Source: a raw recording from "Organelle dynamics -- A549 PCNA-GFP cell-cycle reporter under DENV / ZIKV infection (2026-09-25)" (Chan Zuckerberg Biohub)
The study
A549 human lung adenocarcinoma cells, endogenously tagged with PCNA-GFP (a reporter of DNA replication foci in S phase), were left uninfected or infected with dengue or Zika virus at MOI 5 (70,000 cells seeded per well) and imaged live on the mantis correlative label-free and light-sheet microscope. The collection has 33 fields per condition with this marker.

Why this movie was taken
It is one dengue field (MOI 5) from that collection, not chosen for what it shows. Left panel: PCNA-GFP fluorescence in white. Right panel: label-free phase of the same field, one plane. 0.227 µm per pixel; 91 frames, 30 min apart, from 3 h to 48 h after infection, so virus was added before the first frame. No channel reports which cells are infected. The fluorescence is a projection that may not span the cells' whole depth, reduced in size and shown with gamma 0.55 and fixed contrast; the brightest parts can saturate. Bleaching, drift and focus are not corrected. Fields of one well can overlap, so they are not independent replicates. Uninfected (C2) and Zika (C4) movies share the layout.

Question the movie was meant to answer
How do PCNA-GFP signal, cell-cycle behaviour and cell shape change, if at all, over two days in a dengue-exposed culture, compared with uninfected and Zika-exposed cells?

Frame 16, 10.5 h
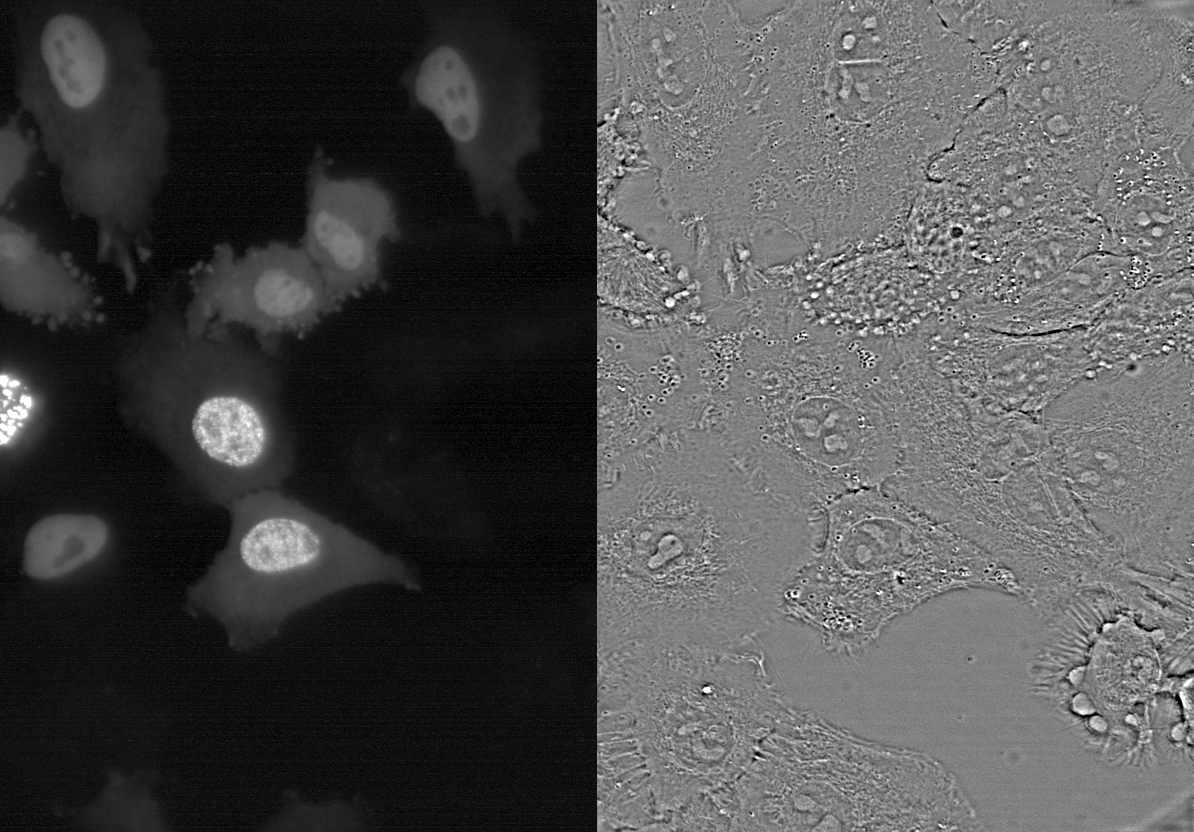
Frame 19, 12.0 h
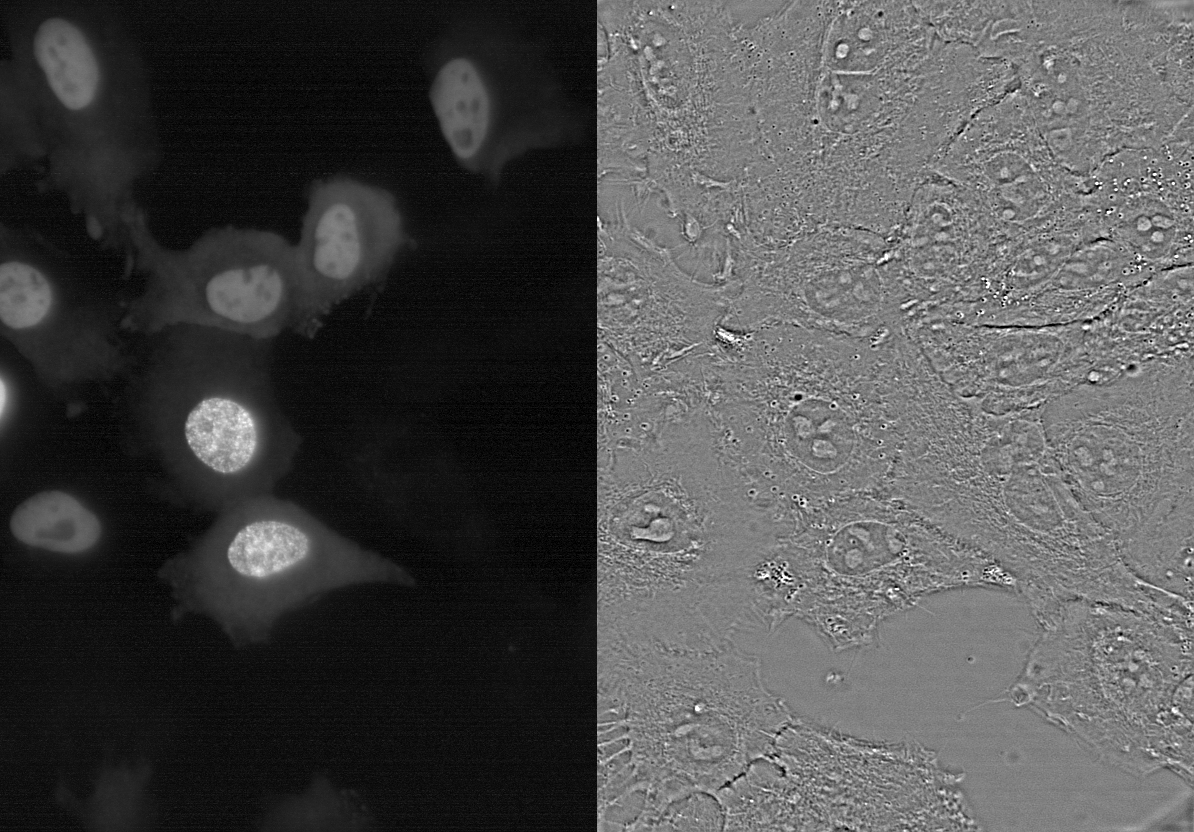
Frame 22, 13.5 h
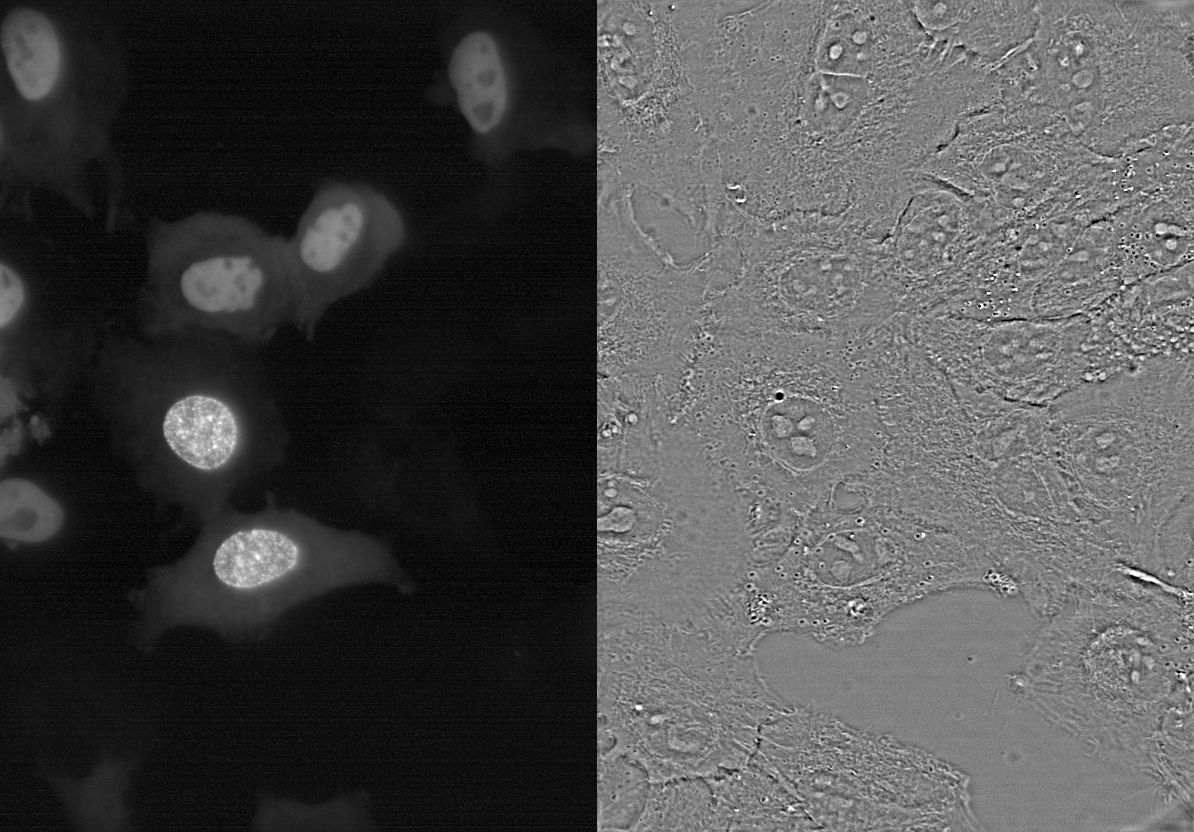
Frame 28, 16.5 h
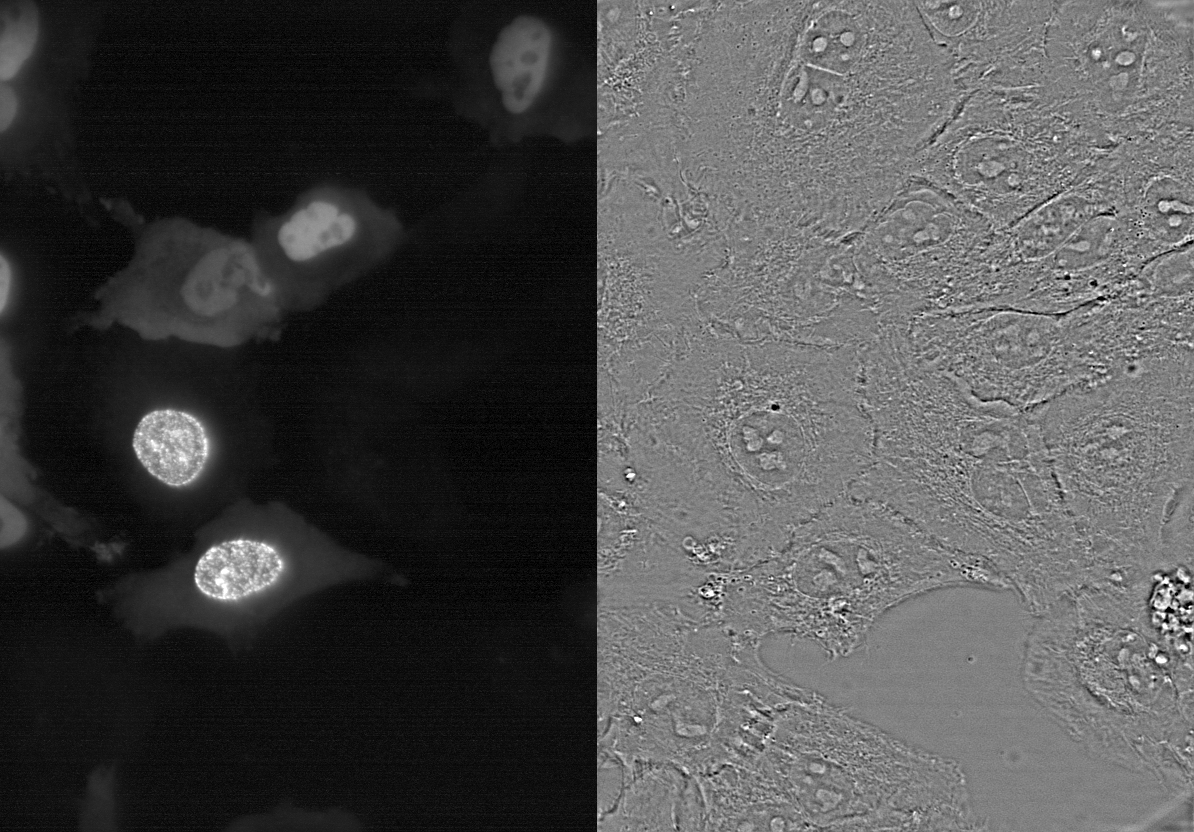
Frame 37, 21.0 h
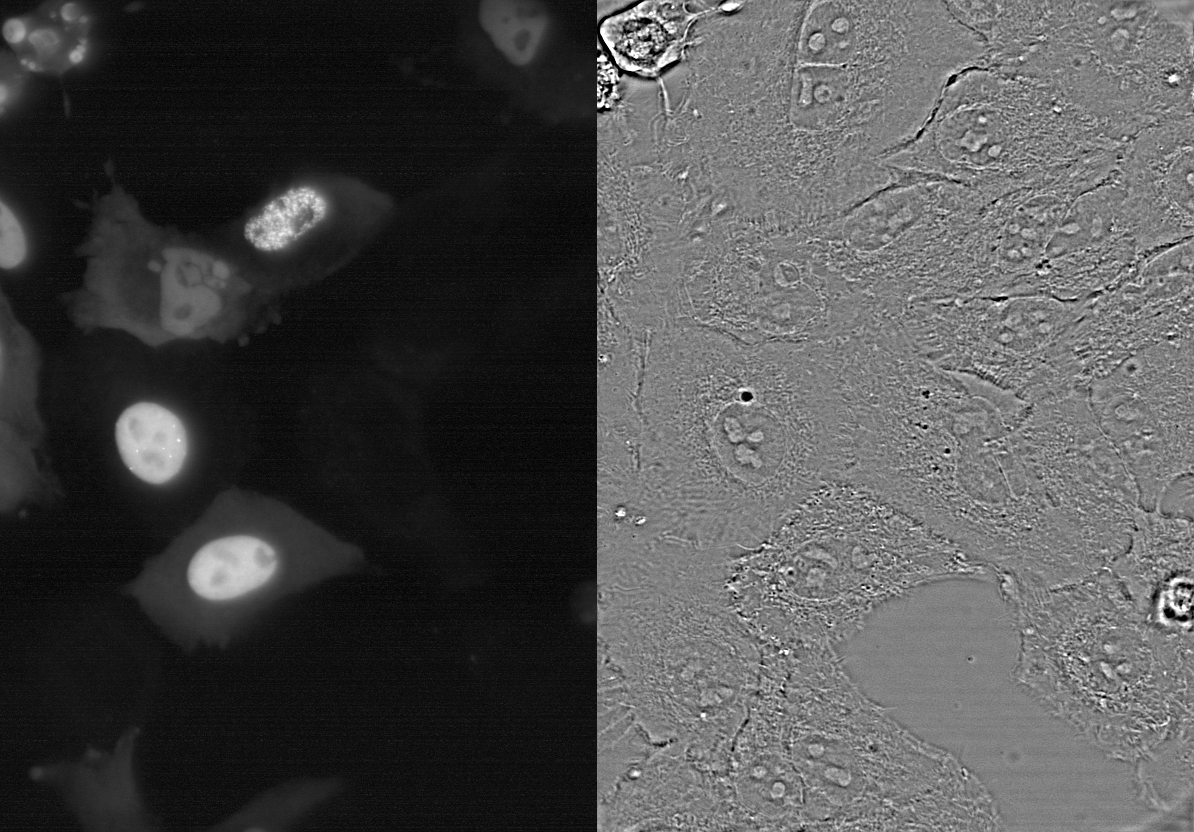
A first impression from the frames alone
Later-born cells seem slower to restore PCNA to the nucleus. Seen: newborns of 10.0 h show distinct nuclear PCNA by 10.5 h and clear contrast by 12.0 h. The upper sister's daughters (born 25.0 h) are nearly even at 26.0 h and keep much cytoplasmic PCNA for many hours. The lower sister's daughters rebuild almost none before collapsing. The lower-edge cell (46.5 h) still has weak contrast at 48.0 h. Inference: nuclear import or envelope sealing after mitosis may worsen with time in this culture. Flavivirus proteases have been reported to affect nucleoporins, so a viral route is conceivable, but cell thickness, damage inherited from mothers, light exposure and few divisions are alternatives.

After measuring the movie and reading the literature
Slow nuclear refilling also occurs without virus
Some cells born later in these two-day movies take hours longer to gather the replication protein PCNA back into the nucleus, but uninfected cells do this too, including one pair that was already slow when filming began, so it is not evidence of a dengue effect.

At mitosis the nuclear envelope breaks down and PCNA spreads through the cell (known); afterwards it is gathered back into the new nucleus. The first reader saw later-born cells in this dengue field doing so more slowly and suggested a failing import or envelope.

What cannot be tested comes first. Nothing marks infected cells, no well was left unilluminated, and no import reporter exists. Of three late divisions in the main movie only one is a clean case: the 25.0 h pair. Its nuclear/cytoplasmic ratio is 1.06 at 1.0 and 1.5 h, 1.5 at 2.5 h and 2.0 at 4.5 h, against 2.2 at 1.0 h and 5.5 at 4.5 h for the pair born at 10.0 h. Nuclei located by phase confirm it. The 25.5 h pair dies and the 46.5 h cell is ambiguous.

Over six movies, late births read lower: median 1.44 (n=8) against 2.07 (n=12) at 1.0 h, and 1.45 (n=8) against 2.97 (n=9) at 2.5 h. Five of eight late ones at 2.5 h fall below every early one. Moving the discs, or leaving out the main movie, does not remove this. But within uninfected cells alone the trend is not significant, and one uninfected movie shows none at 1.0 h. Some early divisions were slow too.

The viral reading fails its control. At 2.5 h, four of seven late uninfected cells or divisions lie below the slowest early one, and three do not. Three of those four were checked against phase outlines and stay at about 0.75-1.3; the fourth is cut by the frame edge. These match the dengue pair. A small added viral effect is untestable here.

The cause is inferred. Light, culture age and generation rise together; light is known to disturb mitosis. Yet an uninfected pair was already even at 3.0 h, staying at 0.8-1.1 to 5.0 h, and the slow 26 h cells belong to the same bright lineage. So lineage or expression level contributes. The projection could also produce part of the effect: cytoplasm above and below a nucleus pulls the ratio towards one, chiefly in compact cells. The spread 25.0 h dengue daughters are less open to that.

Loss of nucleoporins during flavivirus infection is published, so the idea was fair, but nothing here requires it. What remains is a caution: compare nuclear PCNA recovery only with uninfected daughters born at the same hour and of similar brightness. Hand-placed, unblinded discs, few lineages and 30-min frames limit every number.

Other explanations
1. Dengue damage to nuclear pores. For: nucleoporin loss by 24 h is published; the one healthy late dengue pair is slow. Against: uninfected cells equally slow; no infection marker. As an added effect about 10%, not excluded.
2. Lineage or expression level. For: the brightest uninfected lineage is slow in two generations; N/C falls with cytoplasmic brightness (rho -0.47 and -0.64). Against as sole cause: the association with birth time survives allowing for brightness (-0.62, -0.82), and dropping both C_2_0002 late groups (-0.64, -0.79). The 25.0 h pair is not bright. Contributor, about 55%.
3. Projection and thickness: cytoplasm above and below the nucleus pulls N/C towards 1, most in the compact uninfected groups. This could produce part of the low ratios there; the 25.0 h dengue daughters are spread and flat, yet still near 1. Contributor, about 35%.
4. Death sequence: explains the 25.5 h pair.
5. Chance or hand-picking in few divisions: about 30%. Disc shifts alone do not remove the trend.

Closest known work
Nearest opened: PMC5464964 (passages read), endogenous mRuby-PCNA reporter. Same: PCNA goes to the cytoplasm at envelope breakdown and nuclear level stays low for 8-10 h after mitosis before rising. Left over here: wide spread between cells in how fast the nucleus regains its excess over cytoplasm, with some uninfected cells near 1 for hours; the passages read do not report that.
- PMC7354628 (passages read): DENV and ZIKV alter nucleoporins by 24 h. Same: supplies the viral route. Differs: the passages returned contain no PCNA or post-mitotic daughters.
- PMC10620154 (passages read): 488-nm light prolongs mitosis. Differs: measures mitotic duration, not refilling.
- PMC6548778 (abstract opening only): peroxide in mitosis disrupts envelope reassembly. Differs: nuclear shape, added peroxide.
- PMC12440036 / PMC13561880 (abstract openings only): Nup62 loss in mitosis arrests pore assembly. Differs: engineered depletion.

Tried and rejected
- Dim dividing cells in C_3_0015: too close to background.
- The 25.5 h dengue pair as slow recovery: it dies.
- My first nuclear discs in some compact C_2_0002 cells lay on an organelle-rich zone, not the nucleus (including the 0.77 at 5.0 h). Redone with phase outlines; the conclusion held.
- C_2_0002 groups at 22.5 and 26 h were first pooled; each holds two mitoses, and the left 22.5 h cell is not slow (1.93 at +2.5 h), so they were split.
- The well-recovering uninfected 36.5 h division: its measured nucleus touches a much brighter one (0.094 beside 0.389) and has a micronucleus, so haze may raise its ratio. Dropped in a check, the trend stays.
- Brightness alone: partial association with birth time remains.
- Saturation: at most about 0.1% of pixels in sampled frames. Uniform bleaching cancels in a ratio.
- Literature searches found no direct report; weak evidence of absence.

